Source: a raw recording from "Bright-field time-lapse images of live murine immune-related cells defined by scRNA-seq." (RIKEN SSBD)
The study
Single live mouse cells were filmed in bright field, then isolated by an automated cell picker and profiled by single-cell RNA sequencing, which gave each cell its type. One set covers three cell lines (T cell, leukemia, hematopoietic progenitor); the other covers primary blood CD4+ T, CD8+ T and B cells.

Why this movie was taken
It is one of many single-cell recordings made to pair label-free images with a sequencing-based cell type. This cell was assigned to the leukemia line; the lines were apparently imaged as a mixture (inferred from the file name). No treatment, stimulus or control is recorded; medium, temperature and substrate are unknown. Single panel, greyscale transmitted light, one focal plane, 20x objective; brightness is optical contrast and depends on focus, not a reporter. 30 frames, 1 min apart, 0 to 29 min, none dropped or averaged. The field is 32 x 32 µm, enlarged 4x to 0.08 µm per pixel, with fixed contrast. The crop appears to be re-centred on the cell in each frame (inferred), so travel cannot be measured and surroundings may shift. Any other cell in view is of unknown type. The recording was not chosen for an event and may be uneventful.

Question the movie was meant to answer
What do the shape, outline and internal texture of this cell look like over 29 min, and do they change?

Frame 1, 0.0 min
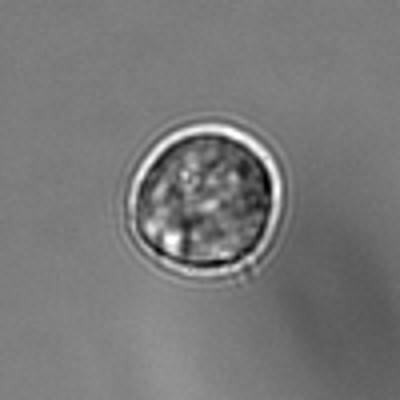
This is a single mouse cell, assigned by its transcriptome to the leukemia line, resting as a nearly round body about 11–12 µm across. Blood-lineage cells of this kind generally grow in suspension. Without firm adhesions to spread them, an actomyosin cortex under the plasma membrane pulls against internal pressure and rounds the cell up. Inside, a large nucleus typically takes up most of the volume, leaving a thin cytoplasm of mitochondria, vesicles and lipid droplets. With no label, contrast comes from refractive index and focus, so organelles cannot be named with confidence. The recording asks how far outline and texture hold steady over half an hour in a cell whose identity is known from sequencing.

At the start the cell looks intact: its edge is smooth and refractile almost all round, with no large blebs or leading lamella, and no cleavage furrow. The interior is coarsely mottled, and no nuclear boundary can be traced. The brightest granules cluster near one edge, probably vesicles or lipid droplets in a pocket of cytoplasm beside the nucleus. About 65–70° further round the rim, away from that cluster, a tiny rough tuft interrupts the otherwise smooth surface; it could be a cluster of fine membrane projections or attached debris, and whether it moves or persists should help separate these.

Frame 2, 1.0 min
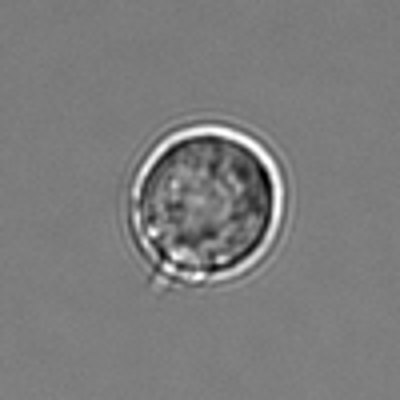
The cell keeps its size and becomes slightly rounder, so cortical tension still dominates its shape, but its surface has rearranged within a minute. The rough tuft is gone from its first site, and a larger, more refractile one now projects about 60° further round the cell. Beside it the rim is broken into bright beads, as if the membrane there were ruffled or carrying short, actin-supported projections. The cell probably withdrew one cluster and built another, since such protrusions can turn over in seconds to minutes in other blood-lineage cells.

A simple in-plane roll does not explain the shift. The bright granules stay near the same edge, now spread into several smaller spots, and the coarse mottling still matches that of a minute ago, turned by only about 10° and in the opposite sense to the tuft. Debris sliding over the surface, or out-of-plane tilt, is not excluded by one interval. The rest of the outline stays smooth, with no large bleb or cleavage furrow.

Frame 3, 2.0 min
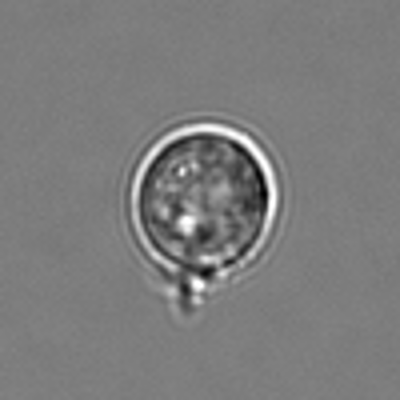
The cell now concentrates its surface activity in one place: the ragged patch of rim has gathered into a single knobbly protrusion reaching about 3 µm beyond the body, while the membrane that was beaded beside it is smooth again. The body stays round and about the same size, so the cortex probably still holds tension everywhere except at this site, where actin-driven folds or small blebs may be pushing out. The protrusion sits about 20° round from the last tuft, close enough to be the same structure enlarged and shifted. Its growth favours a cell-made projection over passive debris, though debris rotating into view is not excluded. A small uropod-like pole is possible, but the body has shifted less than 0.5 µm against the faint fixed background, so no direction of travel marks this side as a rear.

Inside, a large refractile granule now lies well in from the edge, and smaller ones have appeared on the same side. Either vesicles moved inward or the cell tilted, and a focus change could contribute.

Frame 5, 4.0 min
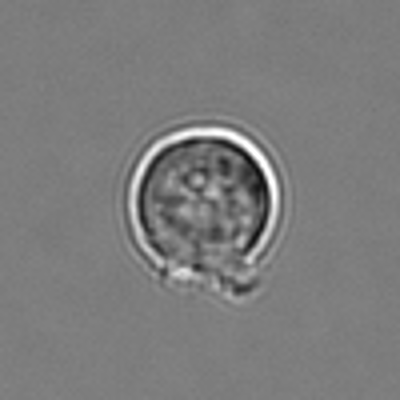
The cell keeps remodelling one sector of its cortex, and this now deforms the body itself. By 3 min the knobbly protrusion had gone from its site. The membrane there had become smooth but drawn into a blunt corner, while a thin, ragged tuft stood about 80° round the cell, with a nearly straight edge between the two. By 4 min the tuft and corner are gone, and a broad ruffled front with a folded lobe at one end interrupts about a fifth of the rim between those sites.

Actin-driven ruffles, perhaps with small blebs, probably build and collapse here within a minute, while actomyosin tension keeps the rest round. Corner and broad front together make passive debris alone unlikely, and the quick shifts weaken the uropod idea from 2 min. Tumbling could still bring different parts of one active pole into profile.

The large bright granule faded by 3 min and is no longer distinct, through movement or a focus change.

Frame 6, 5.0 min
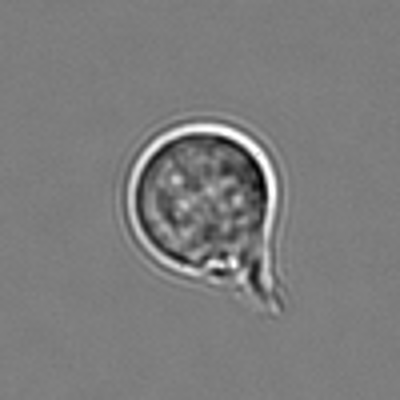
The cell has drawn its active sector into a polarised tail, the clearest asymmetry so far. The folded lobe at one end of the broad ruffled front has lengthened within a minute into a tapered process reaching about 5 µm beyond the body. The far end of that front has closed back into smooth rim. Bright, probably vesicle- or fold-rich material now sits at the base of the tail.

One flank runs from the round body into the tail as a smooth, slightly concave line, which suggests membrane and cortex under tension rather than a pressure-inflated bleb. The tip is frayed, like fine membrane fibres. Contraction could be gathering a uropod, as in motile leukocytes. A tip stuck to the substrate and stretched by a retreating body is less likely, because against the faint fixed background the body shifted less than 0.5 µm, and not away from the tail. This revives the uropod idea I marked down at 4 min, though persistence is untested.

The rest of the body stays round. Its coarse mottling still matches that of a minute ago with less than 10° of rotation, so the tail is real remodelling rather than another side of the cell rolling into view.

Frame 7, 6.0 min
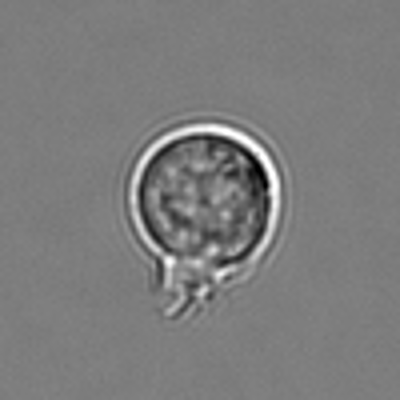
The cell keeps a single active pole but rebuilds it within a minute. The tapered tail has become a broad, stubby outgrowth about 4–5 µm wide at its base, ending in frayed, bent folds roughly 4 µm beyond the body. It sits about 50° round from the old tail, over and past the sector where bright material had gathered. The flank that was drawn straight into the tail has rounded up again, so the tension pulling on it has probably been released.

The bright rim is interrupted at the new base, and granular material there looks continuous with the interior. That suggests a cytoplasm-containing protrusion with actin-driven folds at its end, though overlap in depth could mimic this. The coarse internal mottling has turned by less than 10° while the pole moved about 50°, so the body did not roll the pole round; the membrane itself was remodelled. The change of direction also weakens a tip fixed to the substrate. A uropod-like pole remains possible but is not stable in shape.

The rest of the cortex stays smooth and round.

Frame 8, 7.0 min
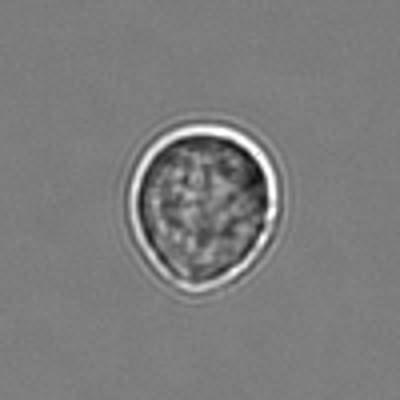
The cell has taken its outgrowth back within a minute, folds included, and its smooth, continuous rim now closes over the former base as a blunt point. The body is teardrop-shaped, about 13 µm along the axis through the point and 11 µm across, with both flanks flattened toward it. Cytoplasm from the stub probably flowed back as its actin support disassembled and the cortex contracted, leaving a cone that tension has not yet rounded off. This supports the 6 min reading of a cytoplasm-filled protrusion and argues further against attached debris. Neither a shed fragment nor a trailing fibre is visible, though a fragment could have drifted away between frames.

The blunt corner recalls 3 min, so such points may mark recent retraction. Tumbling could also hide folds above or below the body. About 60–80° round from the point, the rim is slightly beaded, possibly small new ruffles. The mottling has rearranged again, still with no traceable nucleus.

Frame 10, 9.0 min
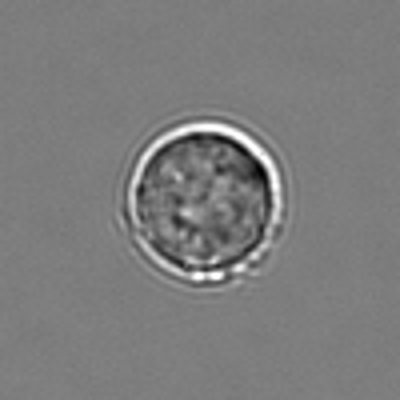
The cell has recovered its round shape and restarted its membrane projections, showing how briefly each structure lasts. By 8 min the pointed end had relaxed into smooth rim, as expected if cortical tension rounds off a retracted stub. About 50° away, next to the rim that was slightly beaded at 7 min, a short rod and faint wisps stood 1–2 µm beyond a broken rim, supporting the idea that those beads were early ruffles. By 9 min the rod is gone and low, bright beads, probably small folds or blebs, spread along roughly 80° of rim, including the former point. A faint step in the rim on the opposite flank may be another fold.

Inside, a paired bright and dark spot keeps nearly the same position from 8 to 9 min, and the coarse mottling as a whole matches with almost no rotation. The body therefore did not tumble much, so the latest change is more likely real cortical remodelling, with actin turnover the likely driver. A dark peripheral zone has stayed on the same side since the start and may be partly optical, so it is a weak landmark. The spread of activity means that no single compact pole stands at this moment, though one could re-form.

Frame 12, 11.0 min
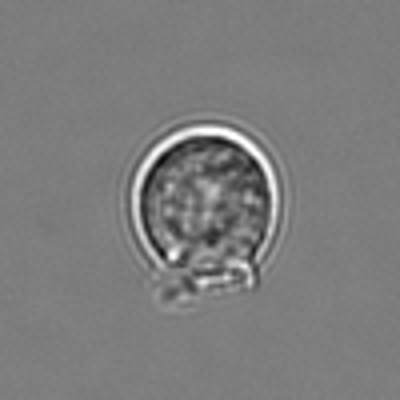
The cell gathers its scattered surface activity back into one pole and then pushes out a broad folded front, about as wide as the one at 4 min. By 10 min the beads on one flank had smoothed away, as had the faint step on the opposite side. Both flanks straightened toward a short gap in the rim, with a pale veil of material about 1 µm beyond it. By 11 min that site carries a ruffled outgrowth about 8 µm wide. One end is a sharply folded ridge, and the other a fainter flap reaching roughly 3–4 µm out.

Actin assembly probably drives these sheet-like folds where the cortex has weakened, while tension keeps the remaining rim smooth. The faint flap may be thin or out of focus. A bright granule, possibly a vesicle, now sits at the base. The coarse mottling can still be matched across both minutes with no more than about 15° of rotation, so the front was built in place rather than rolled into view; some tilt cannot be excluded. The single pole has re-formed, though its shape remains unstable.

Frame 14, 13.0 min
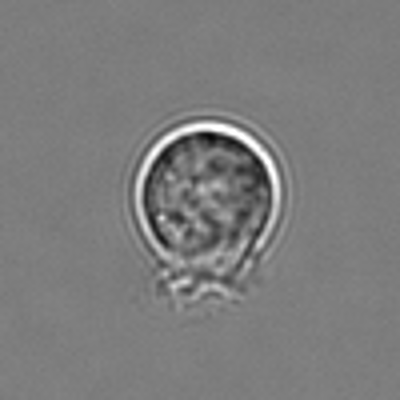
The cell collapses its broad folded front and then rebuilds one in nearly the same sector, all within two minutes, so the active pole recurs even though no single structure lasts. By 12 min smooth rim had closed over most of the old front, leaving only a small, faint beaded tuft about 45° round the cell. By 13 min a new front about 6–7 µm wide carries arched folds and frayed edges, with both flanks tapering toward it.

A pale, less mottled zone now fills the tapered base and is probably cytoplasm drawn or squeezed toward the pole, while the granular body, perhaps including the nucleus, stays behind. Actin assembly could drive the folds while cortical contraction shapes the neck.

From 12 to 13 min the coarse mottling keeps its place with almost no rotation, although the pole moves back by about 60°. The body therefore did not swing or roll the new front into view; it was rebuilt there. From 11 to 12 min the interior cannot be matched, so tumbling could have hidden part of the front at 12 min.

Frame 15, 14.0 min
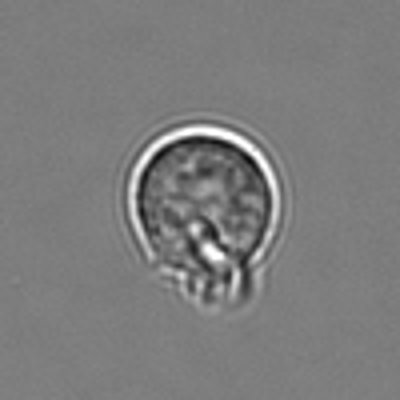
The cell now holds its active pole in nearly the same sector for a full minute while rebuilding the membrane there. The arched folds have given way to several ridge- or finger-like folds pointing outward, across a base about 8 µm wide and reaching roughly 3 µm beyond the body. Continued actin turnover probably reshapes the folds without dismantling the pole.

A strongly refractile rod, 3–4 µm long with a rounded inner end, now lies over the body and runs toward these folds. It may be a ruffle folded back above or below the cell and seen edge-on. A membrane infolding or an elongated vesicle cluster is also possible, and one focal plane cannot decide.

The pale zone at the base is no longer distinct and the tapering neck has shortened, so cytoplasm may have been redistributed as the body rounded. The bright granule near one flank is also lost and the mottling has changed, so tumbling or a focus shift may contribute. The remaining cortex stays smooth and taut.

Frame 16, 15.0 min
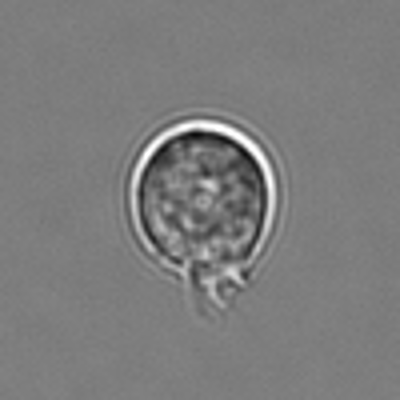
The cell keeps its active pole in the same sector for a third consecutive frame but narrows it, so the site is now outlasting the structures built on it. Smooth rim has closed over one side of the front, shrinking its base from about 8 to 5 µm. The crowded ridges have thinned into a few separate strands and a small loop, the faintest reaching about 4 µm out. Cortical tension is probably drawing the edges of the gap together while actin-supported folds partly disassemble, leaving narrow folds or fibre-like remnants.

The refractile rod over the body has vanished within a minute. That fits a membrane fold that flattened or swung away better than a lasting vesicle cluster, although a tilt or focus change could also hide it.

The rest of the body is round and taut. Its mottling is finer and again unmatched, and the small central ring may be an optical effect of a round cell rather than an organelle.

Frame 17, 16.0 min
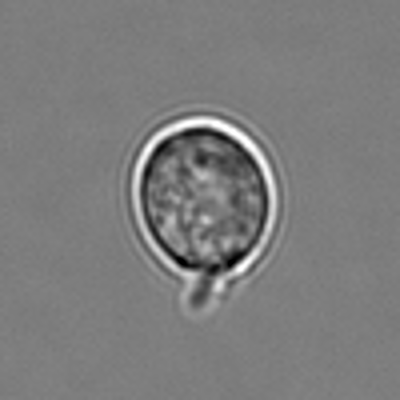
The cell draws its active pole into one compact, finger-like process and closes the cortex around it. The loose strands and loop have given way within a minute to a smooth, blunt stub reaching about 3–4 µm out, with a small refractile bead at its side. The stub's dark core and bright edge resemble those of the body and meet it at a narrow neck, so it probably contains cytoplasm. Cortical contraction may be squeezing material into it as the folds collapse or fuse. A bleb, a short uropod or a rolled-up fold all remain possible.

Both flanks now taper toward the neck, making the body slightly egg-shaped, as if tension were focused there. The site has lasted four consecutive frames, which modestly strengthens the case for a uropod-like pole.

Inside, a dark spot paired with a bright one may be the pair seen a minute ago, shifted by less than 1 µm away from the pole, but the mottling as a whole no longer matches. Tilt or a focus change is therefore possible here, and the persistence of the site is stronger evidence for real remodelling than the interior is. The central ring has vanished, consistent with an optical effect.

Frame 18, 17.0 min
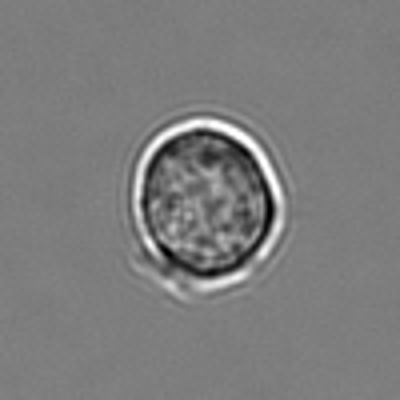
The cell dismantles its finger-like process within a minute, leaving a thin flap beside a nearly closed rim. The neck and dark-cored stub are gone. About 25–30° round from the stub, a faint sheet roughly 5 µm long lies almost parallel to the surface and 1–2 µm off it. Cytoplasm in the stub probably drained back as the cortex contracted, while its membrane collapsed or folded sideways into the flap. A new ruffle beside a retracted stub would look similar.

Tension has also been redistributed. The sharp taper into the neck is gone, but the body has not rounded up: it stays about 15% longer than wide. A blunt corner with one straightened flank now stands about 85° from the old neck, on the side away from the flap. Such corners resembled recent retraction at 3 and 7 min, but no protrusion stood here at 16 min, so that reading is not general; uneven cortical contraction or an early outgrowth may also make them.

The dark internal spot stays nearly in place, and the coarse mottling matches with almost no rotation, arguing against a large tumble. The stub's brief life weakens the case for a stable uropod.

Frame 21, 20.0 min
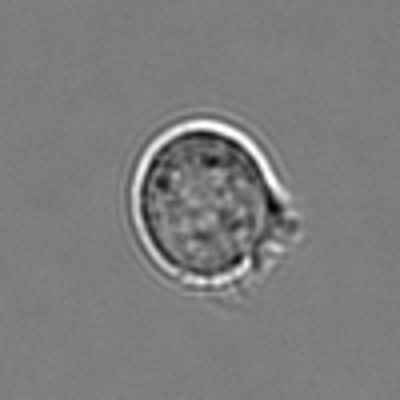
The cell shifts its surface activity between two parts of the cortex and ends by pushing out a broad folded front. By 18 min the flap had shrunk to a small beaded gap in the rim, while a tuft emerged exactly at the blunt corner on the other side. That corner therefore probably marked an early site of outgrowth. The flanks leading to the two sites were drawn straight, and the body was then at its most elongated, about 12 by 10.5 µm, as if the cortex were pulled between them. By 19 min the tuft had withdrawn without trace, and the gap held a knob about 2 µm wide with a ring-like outline, perhaps a small bleb or curled fold. By 20 min the knob is reduced to beaded rim, and ruffles about 6 µm wide reach roughly 3 µm out near the former tuft, drawing one flank straight.

The dark internal spot hardly moves throughout, and the coarse mottling matches from minute to minute with less than 10° of rotation, so tumbling is unlikely to explain the switch. Local actin assembly and cortical contraction probably alternate between the sites, perhaps competing for shared actin or membrane. This further weakens the case for a stable uropod.

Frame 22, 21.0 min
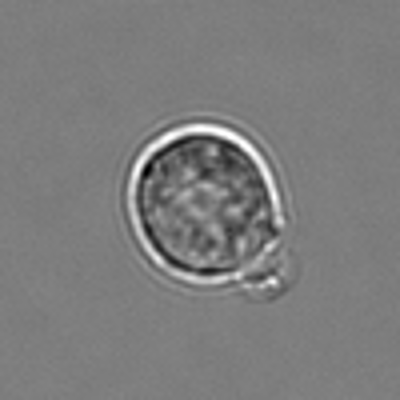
The cell gathers its two neighbouring active sites into one pole and replaces the crowded ruffles with a pale, rounded lobe. The beaded rim on one side has smoothed, the ruffles on the other have mostly withdrawn, and the lobe sits between them, about 4 µm wide and reaching 3–4 µm out. A thin, nearly straight bright line, about 4 µm long, separates it from the granular body. This may be cortex re-forming across the base of a bleb or thin membrane sheet, although an overlapping fold could look the same. A bright bead along the lobe's outer side may be a remnant of the folds.

The flank that was drawn straight has become convex, so tension there has probably eased as cytoplasm filled the sector. Individual dark spots can no longer be paired with certainty, but the coarse mottling as a whole still matches that of a minute ago with about 10° of rotation or less, so the lobe formed by remodelling and not by a large roll. The convergence also suggests that the sites at 20 min were edges of one broad active sector, rather than separate competitors.

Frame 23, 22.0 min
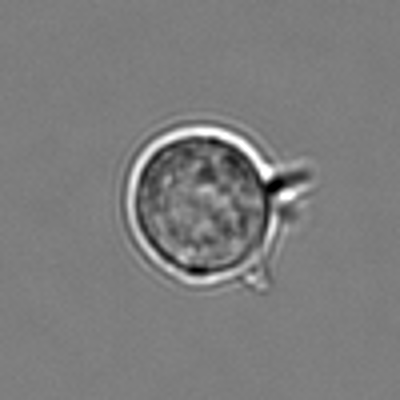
The cell splits its surface activity again. Within a minute it withdraws most of the pale lobe, leaving a beaded tuft about 2 µm long, and pushes out a new straight process about 65° round the cortex, where the rim was smooth. The process reaches about 3–4 µm out. Its dark core and bright parallel edges meet the body at a strongly refractile base, so it may be a cytoplasm-filled finger like the stub at 16 min, though a folded sheet seen edge-on would look similar. Local actin assembly probably drives it.

Smooth rim now separates the two sites, while the body is rounder, suggesting that cortical tension closed most of the lobe's base as cytoplasm returned. A dark internal patch and a dark spot against the rim keep nearly the same places, which argues against a large roll, although finer mottling changed. The single pole I described at 21 min was therefore temporary.

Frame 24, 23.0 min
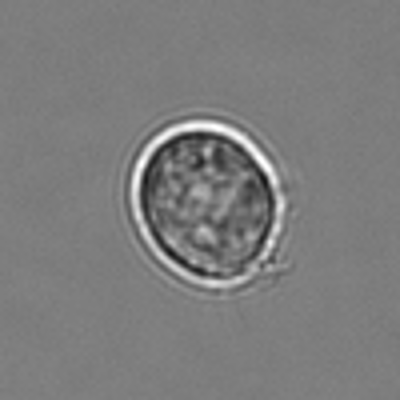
The cell takes back its straight process within a minute, leaving the older, weaker site as its clearest remaining surface activity. Smooth rim covers the former base of the process, with a straightened flank and a slight corner nearby. The process probably lost its actin support while cortical contraction returned any cytoplasm it held. It could instead have folded above or below the body.

The beaded tuft persists but has thinned into fine granules and a faint strand reaching about 1–2 µm out. The rim between it and the corner is thin and slightly beaded, so this whole sector may still be remodelling. The body is now mildly egg-shaped, longest toward the tuft, which suggests uneven cortical tension.

Two dark internal patches, if they are the same ones, shifted about 1 µm in the same rotational direction as the tuft, about 10° around. A small roll is therefore possible, but it would not explain the loss of the process. The dark spot against the rim is no longer distinct.

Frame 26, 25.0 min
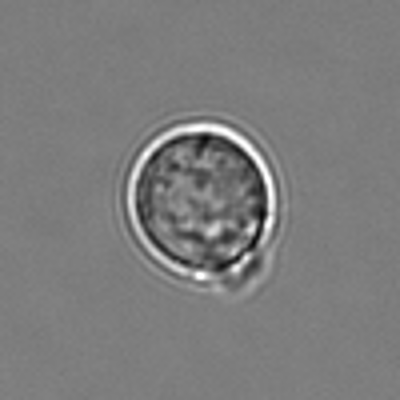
The cell again splits its surface activity into two sites and then replaces both with one lobe between them. By 24 min the central tuft had given way to smooth, nearly straight rim. A sharp fold reached about 1–2 µm out at the former corner, while a small gap with a pale veil opened about 80° away. The corner therefore probably marked early outgrowth, as at 17–18 min, with actin assembly driving the fold and cortical tension flattening the rim between the sites.

By 25 min the fold is gone and the rest of the body has rounded. The lobe, about 5 µm wide and 2–3 µm high, has a darker interior and a bright line at its base, resembling the one at 21 min. It may be a bleb with cortex behind it, or a folded sheet overlapping the rim. The repeated sequence favours one broad active sector, but not a fixed uropod.

A bright internal streak at 24 min is lost, but the coarse mottling matches across both minutes with almost no rotation. The sites therefore changed by remodelling of the surface rather than by rolling, although a small focus shift may explain the lost streak.

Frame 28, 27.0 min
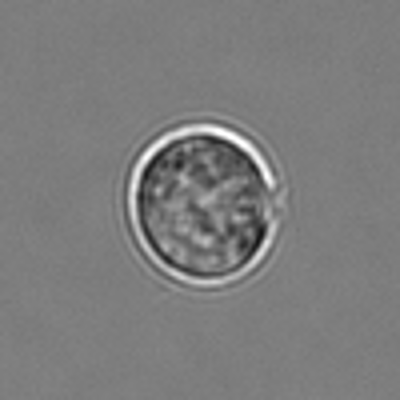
The cell takes back its broad lobe and scales its surface activity down to a small site about 55–60° further round the cortex. By 26 min a thin but continuous rim closed over the lobe's base, leaving a bright bead in the rim and a short refractile streak just inside it, probably remnants of folded membrane. About 45° from the old lobe, a faint granular tuft reached 2–3 µm out from beaded rim. By 27 min the bead and streak are gone, and the tuft has shortened to pale folds about 1 µm beyond a gap roughly 3 µm wide.

Cortical contraction probably returned the lobe's cytoplasm while local actin assembly built the finer projections. The body stays nearly round, as if tension remains fairly even.

If the bead is one structure, it shifted about 20° in the same sense as the pole from 25 to 26 min, less than the activity did. The coarse mottling can be matched across both minutes with no more than about 20° of rotation, and that in the opposite sense, so rolling does not carry the pole round. Some tilt out of the plane remains possible.

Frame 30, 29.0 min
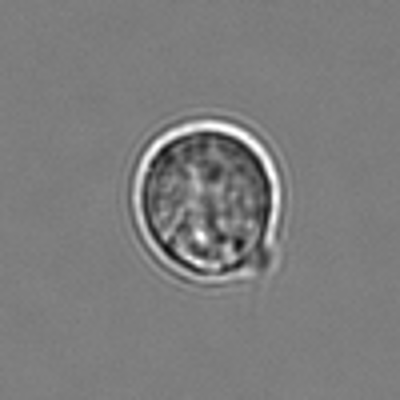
The cell abandons its small active site, starts another about 50° round the cortex, and builds there through the last frame. By 28 min continuous rim covered the old gap, while at the new site the rim thinned and flattened under a pale veil, with a blunt corner beside it. By 29 min a dark-cored knob reaching about 2 µm out occupies this site, with faint wisps extending further. The knob probably contains cytoplasm and the wisps are probably thin membrane folds or fibres. Local actin assembly, perhaps with pressure from the contracting cortex, would explain the growth and the flank straightened toward it.

Dark and bright spots on the opposite flank barely moved from 27 to 28 min, so in-plane rolling does not explain the switch. By 29 min the texture has changed, with bright granules and a dark spot near the pole; vesicle movement, tilt or focus could contribute.

Over the recording, the cell stays rounded without visible division, while its projections repeatedly form and retract within minutes. Its wandering active pole does not establish a fixed uropod.

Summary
This mouse leukemia-line cell stays a taut, rounded body about 11–13 µm across for 29 min while one sector of its surface keeps remodelling. Cortical actomyosin tension probably holds the smooth rim round, while local actin assembly, perhaps with pressure-driven blebbing, pushes membrane out where the cortex yields. A small tuft at 0 min gives way to a broad ruffled front (4 min), a tapered tail (5 min) and a stubby, folded outgrowth (6 min). By 7 min these have been withdrawn, leaving a teardrop body that rounds up by 8 min. Large folded fronts return at 11 and 13–14 min, then narrow to strands (15 min) and a finger-like stub (16 min). From 17 min activity moves among nearby sites, forming lobes at 21 and 25 min and a straight process at 22 min. Projections become smaller by 27 min, and a new dark-cored knob stands at 29 min. The cell hardly travels: against the faint fixed background the body moves at most about 3.4 µm from its position at 1 min (by 19 min) and ends about 2 µm from it. It shows no division or lasting spreading.

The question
The movie answers this in large part. For shape and outline the answer is clear: the body remains rounded, with brief teardrop or egg-shaped distortions (7, 13, 16–18 and 23 min), while its projections change between almost every pair of frames. Compare 0, 6, 14, 21 and 29 min. The interior is coarsely mottled throughout, with shifting bright granules and no traceable nucleus. This mottling is not random from frame to frame: in about two thirds of one-minute intervals it matches with less than 20° of rotation, where about 5% would by chance, and the share falls to about a quarter after 6–8 min. The texture therefore turns over in minutes, through vesicle movement, tilt or focus change, which one plane cannot separate. Because it often stays put while the pole moves by 50° or more (5–6, 12–13 and 21–22 min), in-plane rolling does not explain those outline changes. Two other leukemia-line cells in the set differ from this one, one with larger tails and one with a mostly smooth outline, and a progenitor-line cell also forms large protrusions, so these features do not by themselves mark the leukemia line.

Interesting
1. Individual projections last a minute or two at most, yet major outgrowths keep returning to the same broad side while the opposite cortex stays mostly smooth (6, 14, 21, 29 min). The cell may have a weak, wandering polarity. A uropod marks the rear of a migrating leukocyte (PMC2808253), but this cell shows no sustained travel, and its largest shift, between 15 and 19 min, was toward the active side; stage error may contribute to such small shifts. I am moderately sure of the bias and unsure of its cause. Labelled actin, myosin and ezrin could test for a uropod or a leading edge.

2. Lobes with a bright basal line, one pale and one darker inside, appear at 21 and 25 min, between recently active sites. They may be blebs with cortex behind them, or overlapping sheets; confidence is low. Blebs grow within tens of seconds (PMC9337749), too fast to follow at one frame a minute. Imaging membrane and F-actin in 3D every second or so, with blebbistatin or CK-666, could separate these.

3. Blunt corners preceded outgrowth at 17–18 and 23–24 min, but those at 3 and 7 min looked like retraction. Early corners may mark weakened or newly assembling cortex; confidence is low to moderate. Scoring corners blind across many cells, then imaging cortical actin, would test this.

